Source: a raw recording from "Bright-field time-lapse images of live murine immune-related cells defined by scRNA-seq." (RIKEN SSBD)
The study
The depositors filmed single live mouse cells, then isolated each with an automated cell picker and profiled it by single-cell RNA sequencing, which gave its type. One set covers three cell lines (T cell, leukemia, hematopoietic progenitor); another covers CD4+ T, CD8+ T and B cells from blood.

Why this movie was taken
It is one of many recordings in a collection pairing live-cell appearance with sequencing-defined type, and was not chosen for any event. The centred cell was typed as leukemia line; the three lines were apparently imaged as a mixture (inferred from the file name). Greyscale bright field, one focal plane, Nikon Ti2-E, 20x objective; brightness is optical contrast and depends on focus, with no fluorescent marker. There are 30 frames, 1 min apart, 0 to 29 min. The 32 x 32 µm crop was enlarged 4x (0.08 µm per pixel as shown; original 0.32), so fine detail is limited. Contrast is fixed. The crop appears re-centred on the cell in each frame (inferred), so travel cannot be read. No treatment or control is recorded; medium, temperature and substrate are unknown.

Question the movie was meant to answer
What do the cell's outline, surface and internal texture look like over 29 min, and do they change?

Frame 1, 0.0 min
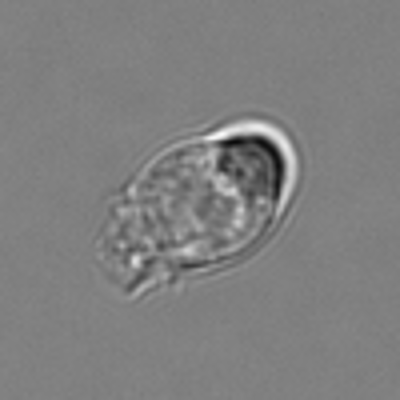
The system is a single live mouse cell, typed afterwards by its transcriptome as a leukemia line. Blood-lineage cells like this usually carry a large nucleus in limited cytoplasm, beneath a membrane held by a contractile actin-myosin cortex. When the cortex is evenly tense, such cells round up; when actin assembly and myosin contraction become lopsided, they polarize, with protrusions at one end and often a contractile tail at the other. The recording asks whether outline, surface and internal texture hold or change over 29 min, with no stimulus recorded.

The cell begins strongly polarized, roughly 19 by 10 µm. One end forms a smooth dome with a strong bright-and-dark rim, suggesting a thick, steep edge, though focus contributes to this. The opposite end is low in contrast and ragged, with small folds and a finger-like projection, consistent with thin ruffling membrane or a tail with retraction fibres. A single frame cannot show which end leads. The cell body between is granular, probably vesicles and organelles over or around the nucleus, whose border is not clear; a beaded bright arc separates it from the dome. The continuous outline and absence of widespread blebs give no obvious sign of death.

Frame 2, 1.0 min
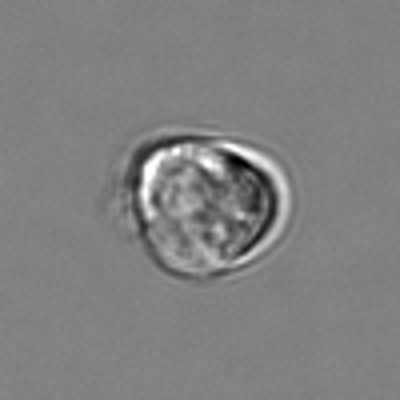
The cell has pulled in its ragged end and rounded up within one minute, going from about 19 by 10 µm to roughly 12 by 12 µm. The finger-like projection and most of the folds are gone, leaving only faint wisps outside the new edge, perhaps the last ruffles or retraction fibres. The smooth dome persists as a slightly pointed side, so some asymmetry remains. Retraction this fast is probably driven by myosin contraction of the cortex, together with loss of actin support or adhesion at the ragged end. The contents probably pile up into a taller body: the footprint shrinks, and the once low-contrast end gains a strong rim.

A tilt or roll that shows the cell more end-on could also shorten its outline, and focus may add to the rim contrast; one interval cannot exclude this. The granules are rearranged and the beaded arc is no longer recognizable, while the outline stays intact without obvious blebs.

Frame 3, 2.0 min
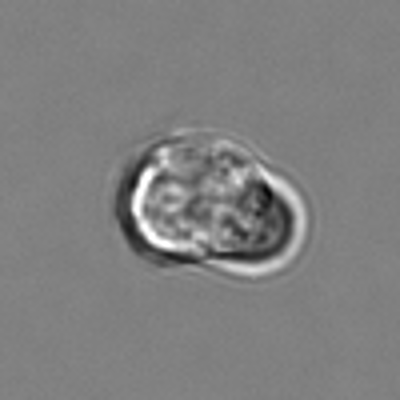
The cell is lengthening again, so the rounding was a brief pause rather than a lasting collapse of polarity. Its outline goes from about 12 by 12 µm to roughly 15 by 11 µm as the smooth dome side becomes a distinct rounded lobe, set off by a shallow dent on each flank. A likely mechanism is uneven cortical tension: myosin squeezes the cell around its middle, while a softer cortex or new actin assembly lets the lobe expand. Granules fill the lobe, so it is not a clear, empty bleb; cytoplasm has probably flowed in with it.

The opposite end stays smooth and steep-edged, and its ragged folds have not returned. One flank beside it now has a faint, low-contrast border, perhaps thinner membrane spreading there. The waist is too shallow to suggest division, and no chromosomes or furrow can be made out. A roll could still contribute to the changed length and rearranged granules.

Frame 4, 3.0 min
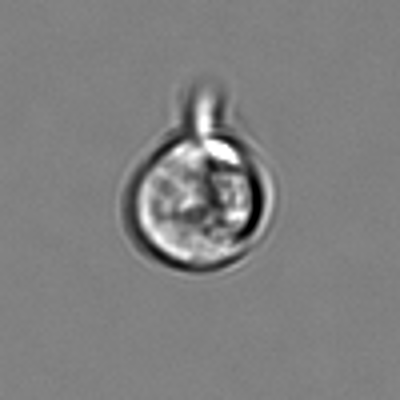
The cell has pulled its body back into a near-sphere and now carries a single stalk, so its cortex is reorganizing from minute to minute. The granule-filled lobe and waist are gone, and the body shrinks from about 15 by 11 µm to roughly 11 µm across, now with a strong rim almost all round. Increased myosin tension has probably drawn the lobe in and made the body taller, though a roll could hide the lobe above or below.

The stalk, about 4 µm long and 2-3 µm wide, projects from the side where the faint, thin border lay. Either that membrane was gathered into a tail, like the uropod of migrating leukocytes, perhaps still held by adhesion, or the cell pushed out a new protrusion. Its tip blurs, so it may rise or dip out of focus. The bright patch and dark crease inside its base could mark folded surface, but I cannot identify an organelle. The stalk is too narrow, and too sudden, to suggest division.

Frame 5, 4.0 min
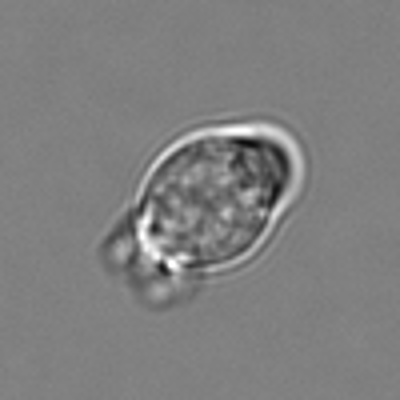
The cell has switched back from a near-sphere to a polarized form, so its rounding at 3 min was again transient. The body lengthens from about 11 µm across to roughly 15 by 11 µm, with a narrower, smooth blunt end. At the other end, the single stalk's place is taken by two low-contrast rounded lobes, each about 3-4 µm wide. They lie roughly opposite the stalk's former position, but the cell may have turned, so I cannot tell whether the stalk split and spread or withdrew while new protrusions formed.

The lobes could be thin ruffles driven by actin, or blebs pushed out by pressure where membrane leaves the cortex. The bright, beaded border at their base probably marks folded membrane or the steep body edge. A slight dent below the blunt end suggests uneven cortical tension.

The rim's contrast has reversed on one side. Opposite contrasts already sat on different sides of the cell at 1-3 min, so this more likely means that parts of the cell tilt or lift relative to the focal plane than that the microscope refocused. The finer internal texture therefore need not mean reorganized organelles, and my earlier use of rim strength as evidence for a taller body was weak.

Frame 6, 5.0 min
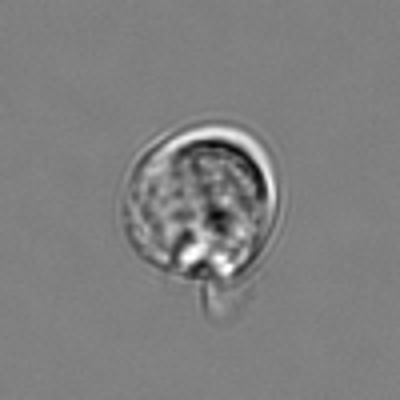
The cell has rounded up for the third time, its body going from about 15 by 11 µm to roughly 12 by 12 µm, while keeping a protrusive pole. The two lobes are replaced by a faint sheet or stalk, about 4 µm long with one sharp edge, roughly opposite the smooth, strongly rimmed cap. A polarized cortex probably persists through the rounding, with myosin tension drawing in the body while one specialized site stays extended. The lobes may have merged or folded edge-on, or been withdrawn and replaced.

At the protrusion's base, bright patches flank a dark notch, consistent with membrane puckering as the cortex pulls inward, as in a uropod-like tail; a ruffle seen side-on would also fit.

Long and round shapes have now alternated every minute, suggesting repeated contraction and relaxation, but this sampling could miss a faster cycle, and rolling could mimic it. The coarser internal dark spots may reflect focus or rotation.

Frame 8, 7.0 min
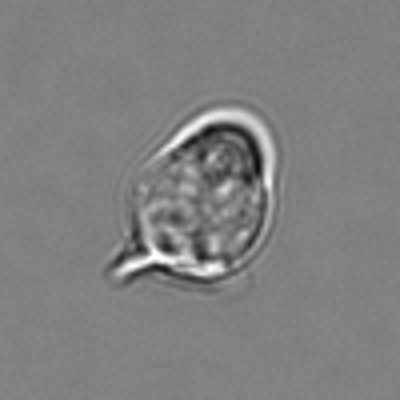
The cell has kept one protrusive pole while its body first stayed compact and then lengthened. At 6 min the body was still nearly round, about 12 µm across, but tapered toward a short bright stub where the faint sheet had been. By 7 min the body is roughly 14 by 10 µm, with a narrower, smooth cap opposite a sharply defined tail about 4 µm long. This repeated arrangement favours a lasting front-back cortical organization, but it is not driving travel: against the fixed background the cell shifts less than 2 µm per minute over this interval.

The tail now leaves from farther round the flank, so the old process may have swung there with a cell rotation, or withdrawn as another formed. A bright ridge runs from its root along the body edge, probably membrane gathered into folds by myosin contraction, as in a uropod; an edge-on ruffle would also fit.

Two compact shapes in a row mean that my suggested minute-by-minute alternation does not hold: the reshaping is irregular. The shifting granules and ring-like spots cannot be assigned to organelles.

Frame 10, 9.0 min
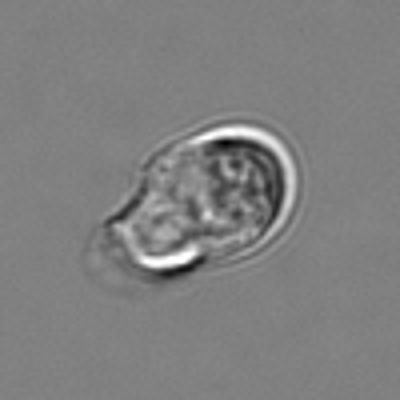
The cell has pushed part of its body out toward the protrusive pole, so the pole is now a broad, granule-filled lobe rather than a narrow tail. At 8 min the body was still a smooth oval, about 13 by 11 µm, and the tail had lost contrast, with a faint membrane fan between it and the body. By 9 min the cell is about 16 µm long. Its lobe, roughly 7 µm wide, is set off from the rounded cap by a sharp dent on one flank and a shallower one on the other.

Myosin tension around the waist probably drives cytoplasm into a softer or actin-supported end, as I suggested at 2 min; a roll could also bring the lobe into view.

A faint, round-edged veil extends 2-4 µm beyond the lobe, consistent with a thin ruffling sheet. The earlier "tail" may therefore have been such a sheet seen edge-on, which weakens my uropod reading and leaves open that this end leads.

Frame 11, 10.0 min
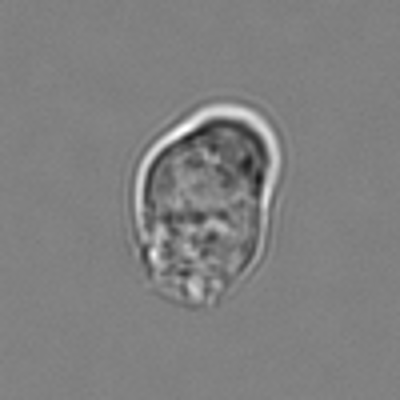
The cell keeps its length, about 16 µm, but seems to have shifted its contents toward the ragged pole. At 9 min a large cap tapered into a lobe about 7 µm wide; now the broad part, about 11 µm across, lies next to the ragged end, and the smooth end is a narrower bulge set off by shallow dents on both flanks. One explanation is that a myosin-rich constriction moved along the body toward the smooth end as cytoplasm passed through it. In swimming fly fat-body cells, actomyosin waves travel rearward and squeeze the body in this way (PMC12148041), which would make the ragged end the front, but that is a guess: the cell as a whole moved less than 2 µm this minute. Its axis has also swung by roughly 40 degrees, so a roll or a new constriction could explain the change.

The thin veil is no longer distinct; small folds and bright patches now mark that end, consistent with ruffles drawn back or overtaken by the advancing body. A paler, less granular zone nearer the smooth end may be the nucleus, though its border is unclear.

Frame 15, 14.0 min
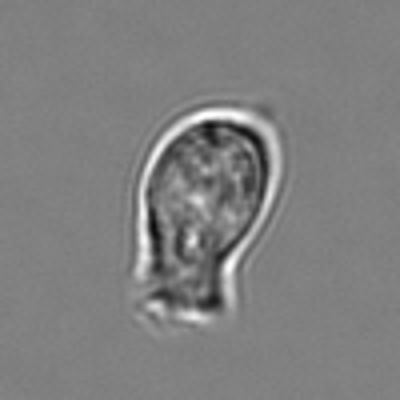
The cell has begun to crawl, ragged pole first. Until 13 min it stayed within about 3 µm of one place while rebuilding that pole; between 13 and 14 min its body shifts about 6 µm toward the pole, and the cap's edge follows by about 4 µm, so this is travel and not just extension.

At 11 min the ragged pole carries a stalk about 4 µm long and, separately, a fringe with finger-like spikes. By 12 min both are withdrawn into a 14 by 10 µm oval, with strong bright and dark patches suggesting folded surface or displaced contents. At 13 min a faint veil spreads some 5-6 µm beyond the same pole, probably an actin-driven sheet. By 14 min a granule-containing neck, 6-8 µm wide with a blunt, ruffled end, lies there and the cell is about 17 µm long.

Cytoplasm has probably advanced into ground first covered by the veil, with the smooth cap as the rear. Passive drift is possible but explains the new neck less well. A step below the cap at 13 min may be a constriction, but the waist now lies nearer the ragged pole, so these frames do not show one ring sliding steadily toward the cap, as I guessed at 10 min.

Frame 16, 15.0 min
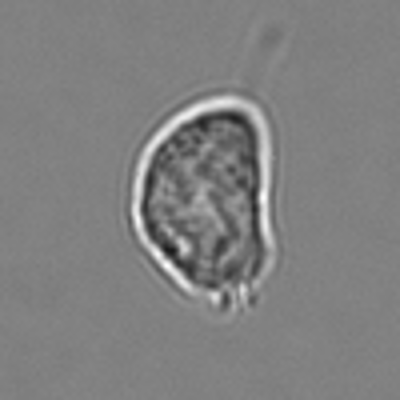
The cell crawls on ragged pole first, covering about 6 µm this minute, and trails a membrane fibre from its smooth cap. Its sharp flank dent flattens and the neck merges into one continuous, bean-like body about 16 by 11 µm. The body now occupies the ground where the neck stood, so cytoplasm has flowed forward into it as the waist relaxed, rather than the neck being pulled back. The ragged front narrows to a few short folds or spikes 1-2 µm long, consistent with the remains of a ruffle or small new protrusions.

A faint streak with a dark smudge near its far end now extends some 5 µm behind the cap. A smudge touched the cap's edge at 14 min; the one seen now lies at about that same place on the background while the cap has moved off. Fixed material joined to a retreating cap is best explained as a retraction fibre stuck where the cell had been sitting, which makes the cap the rear. Retraction fibres of other migrating cells are likewise thin membrane tubes anchored to the substrate (PMC7617726). The fibre lies out of focus, so its true thickness is unknown. The finer granules may reflect focus.

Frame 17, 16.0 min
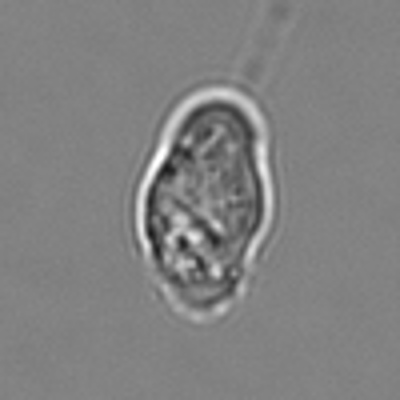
The cell has pushed a new broad lobe from its leading ragged pole and narrowed behind the cap, so it is again long and polarized, about 18 by 10 µm. Where short spikes stood, a smooth, low-contrast front about 6 µm wide now bulges some 2-3 µm past the body edge, either an actin-driven sheet or a pressure-driven bleb. Bright and dark patches crowd its base, probably folded surface or displaced vesicles.

Shallow dents on both flanks now set off the cap. At 14 min the waist lay near the ragged pole, about 14 µm from the cap's tip; now it lies about 4 µm from the tip, yet its place on the background has shifted only about 3 µm while the body moved about 8 µm. This partly revives my 10 min idea of a constriction passing rearward as the body moves through it, though no clear waist links the two at 15 min and it may be a new one.

The advance has slowed to about 2 µm this minute. The outer smudge stays nearly fixed as the cap draws away to about 6 µm, so the fibre lengthens with the cell's travel. A second smudge nearer the cap is probably a bead on the same fibre.

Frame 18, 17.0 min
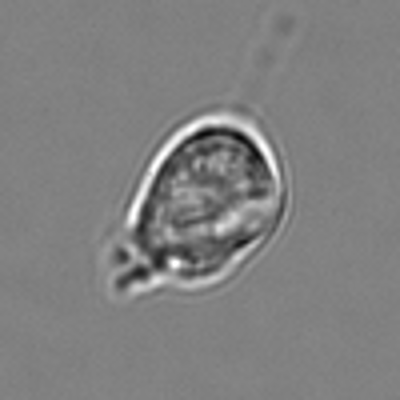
The cell has paused its advance, shortening and broadening into a pear-shaped body of about 14 by 12 µm, while a narrower process now projects from one side of the ragged pole. Its centre falls back by about 1 µm as the lobe is drawn in. The waist behind the cap is gone, so the constriction has probably relaxed as the cortex drew the contents together; a roll could also shorten the outline. The process, 3-4 µm long and apparently forked, has dark creases and a bright spot at its base, consistent with folded ruffles or a gathered remnant of the lobe. The protrusive site has therefore shifted around the pole, or one site closed while another opened. One flank has a weaker rim, perhaps a thinner or tilted edge.

The outer smudge on the fibre still sits within about 1 µm of its earlier place, some 6 µm from the cap, so the attachment holds while the cell stalls. The smudge now about 3 µm inside it lies farther out than the inner bead of 16 min. It is either a new bead or one that slid along the fibre; the shorter spacing does not count against a fixed outer end.

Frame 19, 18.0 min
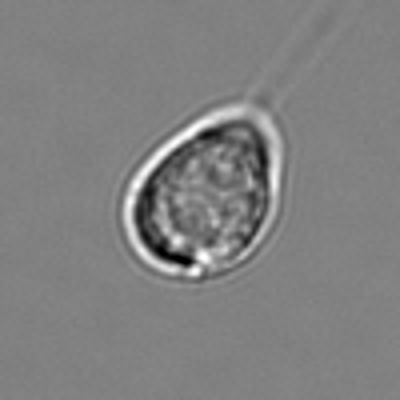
The cell has resumed its run, advancing more than 6 µm in one minute toward the side where the forked process stood. The body now covers that ground, so it has probably flowed into and over the process rather than simply withdrawing it. The result is a smooth egg about 14 by 11 µm, with its cap drawn into a taper in line with the fibre behind it.

The fibre is now a straight, faint band running from that tip for at least 10 µm, out of the field, without distinct smudges. If its outer end is still where it was, it spans about 12 µm. A straight line joined to a pointed cap suggests tension, as expected when a crawling cell stretches an attachment it has not released; the earlier smudges may have been beads or slack bends.

The leading pole is now broad and rounded, leaving a small notch with bright spots beside a thick dark band, probably membrane folded as the process was overrun or pulled in. A roll could hide part of the process. Rounded outlines inside remain too indistinct to identify the nucleus.

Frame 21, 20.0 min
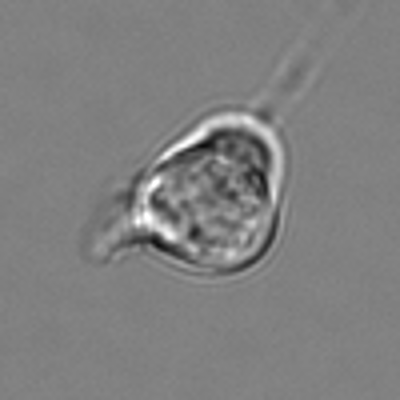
The cell has reached the far end of its run and started to turn back, while reopening its protrusive pole and then moving the active site. At 19 min it advances another 4 µm and pushes out a forked process about 4 µm long from the bright, folded notch seen at 18 min, so that notch was probably a protrusion site that had only paused. The opposite flank of the same pole also draws into a small point with a weak rim. By 20 min the cell has slipped back about 1.5 µm toward the tether. The fork has been withdrawn, leaving a smooth edge, and a process about 4-5 µm long with a faint veil projects near that point.

The tether stays on the cap, so in-plane rotation is unlikely; one site probably lost actin support as another gained it, although a roll about the tether's axis could swap the two sides.

The cap now lies about 15 µm from where the fibre was anchored, a spot outside the field. Dark thickenings reappear along the tether, consistent with beads on a membrane process, so its smooth appearance at 18 min was temporary. The halt could mean that fibre tension has come to balance the cell's pull, or simply that protrusion lost its direction.

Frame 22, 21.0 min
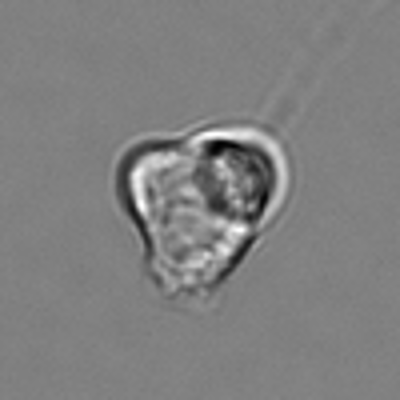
The cell has moved its active pole again while slipping back another 2 µm or so toward its tethered side. The 4-5 µm process is gone, replaced by a smooth, rounded shoulder, while the edge that was smooth at 20 min has tapered into a ragged end with short folds and a faint veil. The body is now heart-shaped, about 15 by 14 µm, with a cleft between shoulder and tethered cap. Local loss of actin support probably let the process collapse as cytoplasm was drawn toward the new site, although a roll about the tether could also carry one side out of view.

A cortical constriction may run from the cleft across to the opposite flank, where the rim changes abruptly, but neither indentation is deep enough to suggest division. The cap and the rest of the body have opposite rim contrast, so they probably lie at different heights; the cap's darker, granular interior therefore need not be a separate compartment or the nucleus. The tether keeps its line but is fainter, either thinner or farther out of focus. Moving back while protruding the other way means the new ragged end is not pulling the cell forward.

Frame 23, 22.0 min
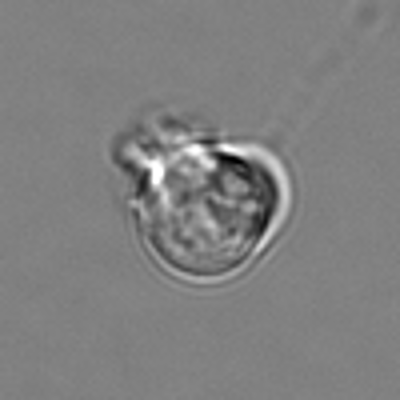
The cell has moved its active pole again, back toward the shoulder side, and rounded up as it did so, while continuing its retreat by about 2 µm toward the tether. The ragged end and veil of 21 min are replaced by a smooth, evenly curved edge. The shoulder has given way to a crumpled cluster of folds, with a stubby process about 3-4 µm long and a bright spot at its root. The cleft is gone and the main body is now about 12 µm across. Cortical tension has probably drawn the contents together while membrane bunches or ruffles at the new site, which may be advancing or collapsing.

Protrusive activity has swapped flanks at each interval since 19 min. This could be competition between two actin-rich sites, but the cell rocking about its tether axis would fit equally well.

Loss of the cleft further weakens any case for division. Rim contrast now matches around most of the body, consistent with cap and body lying at more similar heights. The tether is barely traceable, with one dark smudge about 13 µm beyond the cap. That smudge lies where the fibre's outer end was at 15 min, so the attachment has outlasted the whole excursion; the shrinking gap fits a fibre that is shortening as it draws the cell in.

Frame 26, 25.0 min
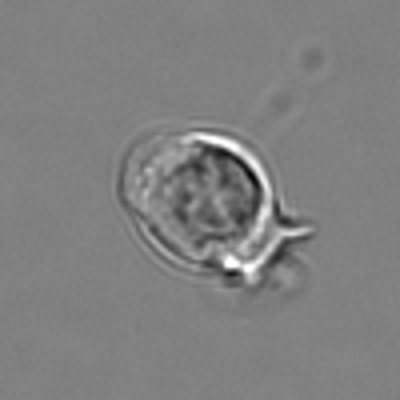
The cell has abandoned its old active site and opened a new one on roughly the opposite flank, while being carried back toward its anchor. At 23 min it moves nearly 4 µm along the tether's line, and the crumpled folds become a single process, 4-5 µm long and folded at its root. By 24 min that process is gone and the return stalls; a smooth, pale lobe swells there, while weak folds appear on the neighbouring edge. The lobe broadens by 25 min and contains fine granules. It could be a pressure-driven bulge filling with cytoplasm, or a thin sheet. A pointed process, bright ridge and faint veil now leave the opposite flank, probably a folded ruffle or gathered tail.

This weakens the fixed cap-versus-ragged-pole polarity I described through 15 min; either the active site was rebuilt elsewhere or the cell turned. The outermost smudge stays fixed on the background while its distance from the cell falls from about 13 to 8 µm, so it is the cell that moves. Movement toward the anchor without a protrusion leading that way suggests that fibre tension draws the cell back, though crawling is not excluded.

A darker, round region about 7-8 µm across may be the nucleus, or just the thicker body.

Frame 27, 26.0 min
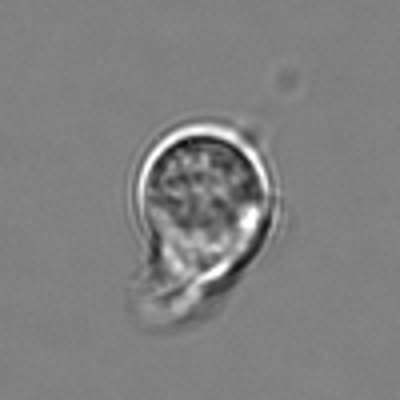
The cell has gathered itself back into a smooth cap and one tapered, ragged pole, undoing the two-sided protrusion of 25 min. The pale lobe is gone, replaced by a strongly rimmed dome about 11 µm across, so cortical tension has probably drawn its contents into the main body. The pointed process on the other flank is also gone. Crossing folds and a faint veil now extend a few micrometres beyond the tapered pole, consistent with ruffles or gathered membrane still gripping the surface; a roll could have moved the old process there.

The cap again faces the fibre's anchor, opposite the ragged pole, so my 25 min suggestion that this polarity had weakened was premature. But the direction of travel is now the reverse of the outward run: the cell moves about 2 µm cap first, and the fixed outer smudge is only about 5 µm from its edge. The ragged pole is therefore trailing, perhaps being dragged. A small dark bump at the cap may be the inner bead. The darker interior now fills the cap, making thick body a likelier explanation than a nuclear border.

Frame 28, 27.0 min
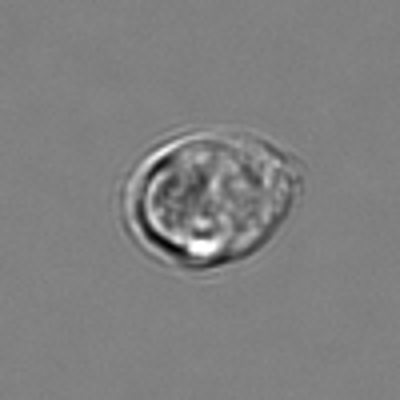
The cell has jumped back about 8-9 µm in this one minute, the fastest movement so far, and now sits over the fibre's anchor. As it did so it drew in its ragged pole and became a compact oval, about 13 by 11 µm, with no free process left. The most likely reading is recoil: the ragged pole lost its grip, and tension in the fibre and cortex pulled the cell home. Neutrophil tethers are known to bear load, the cell jumping when one breaks (PMC4928115); here the pull would come from a tether that held. Active crawling or a push from the medium cannot be excluded at one frame per minute.

The crossing folds and veil are replaced by a closed edge with a bright patch and dark notch just inside it, probably membrane crumpled against the body, although the cell could have rolled and carried the folds over or under itself.

The strong dome at the cap is gone too. One side now has a weak rim and a slight granular corner, consistent with a thinner or tilted edge, perhaps the start of a new protrusion. The cap-and-ragged-pole arrangement I saw restored at 26 min was therefore brief.

Both smudges are out of sight because the cell covers their position. The patchy rim and shifted granules do not reveal a nucleus, and the outline remains intact.

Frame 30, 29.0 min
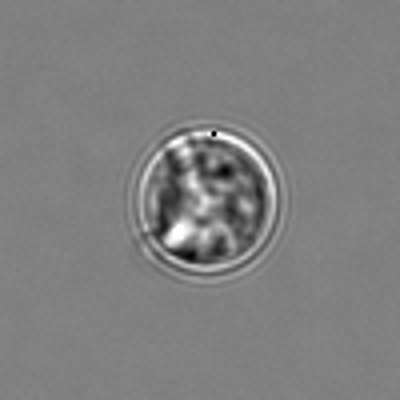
The cell has come home and come to rest: it moves another 3-4 µm by 28 min, centring itself on the fibre's anchor and within about 1 µm of where it began, then barely shifts by 29 min. It also loses its remaining asymmetry and ends as the most nearly spherical form in the movie, probably because it has lost its grip away from the anchor and cortical tension has evened out. It goes from a 13 by 11 µm oval at 27 min to a slightly oval, smooth body about 12 µm across at 28 min, then a circle about 11 µm across. The granular corner I thought might start a protrusion was absorbed by 28 min. An end-on view could exaggerate the roundness.

The interior becomes coarser, and the strong bright patch appears in different places, consistent with rolling, shifting folds or focus. The isolated black dot on the rim is probably a pixel artifact.

Earlier roundings reversed within minutes, so this may be another pause. Mitotic rounding or early injury cannot be excluded, although no chromosomes or blebs are visible. Over 29 min, outline, surface and texture all changed repeatedly without division, around one large trip out and back.

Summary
This leukemia-line cell reshapes by what is probably a balance between cortical myosin tension and local actin protrusion or pressure, and midway it makes one trip out and back on a tether. It began polarized (0 min, about 19 by 10 µm), rounded within a minute, then alternated irregularly between compact and elongated forms. Judged against the fixed image background, it stayed within about 3 µm of one place until 13 min, while a pole opposite a smooth cap built and withdrew stalks, folds, veils and granule-filled lobes. From 13 to 19 min it travelled, ragged pole first, to about 24 µm from its start, in bursts of 4-7 µm per minute separated by a pause at 16-17 min. A fibre with a fixed outer end stretched behind the cap. From 20 min the cell moved back along it, mostly cap first, while protrusions shifted between sides. It jumped 8-9 µm between 26 and 27 min and ended as a still, 11 µm sphere over the anchor, within about 1 µm of where it began.

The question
The movie answers this partly. Outline change is clear: polarized at 0 min, nearly round with one process at 5 min, bean-shaped at 15, heart-shaped at 21 and circular at 29, with many reversals and no steady trend. Surface change is also fairly clear: folds, spikes and veils came and went, and the final edge was smooth, although rolling could hide some structures. Internal texture shifted from fine to coarse, but whether organelles reorganized is unresolved, because focus, tilt and body thickness changed too. The nucleus was never securely identified. One untreated cell cannot show what is typical: of other recordings of this line, one cell stays nearly round and in place, while another, irregular and protrusive, travels about 100 µm.

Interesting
1. The fibre (15-26 min) behaves as a retraction fibre: its outer smudge stays within about 1 µm of one spot while the cell leaves and returns. I am fairly confident it is a cell process anchored where the cell first sat, and moderately confident that its tension powered the final jump. Active return or medium flow could also contribute. Faster filming, cutting the fibre and a membrane dye would test this; the dye would also show whether the beads are migrasome-like swellings, known on such fibres in other cells (PMC7617726).

2. The smooth cap differed sharply in rim contrast from the body at both 0 and 21 min, with a bright border between them. It was the rear during the outward run, so it could be a raised, contracted rear, or simply a tilted part of the cell. My confidence is low. Labelled myosin, a DNA dye and three-dimensional imaging would distinguish these.

3. The closing sphere lost every visible process, unlike most earlier roundings, just after the jump back. Lost adhesion is therefore the explanation I favour, over a pause, mitotic entry or early injury. Longer filming with DNA and viability dyes would separate them, and the cell's own sequencing profile could be checked for cell-cycle and stress genes.

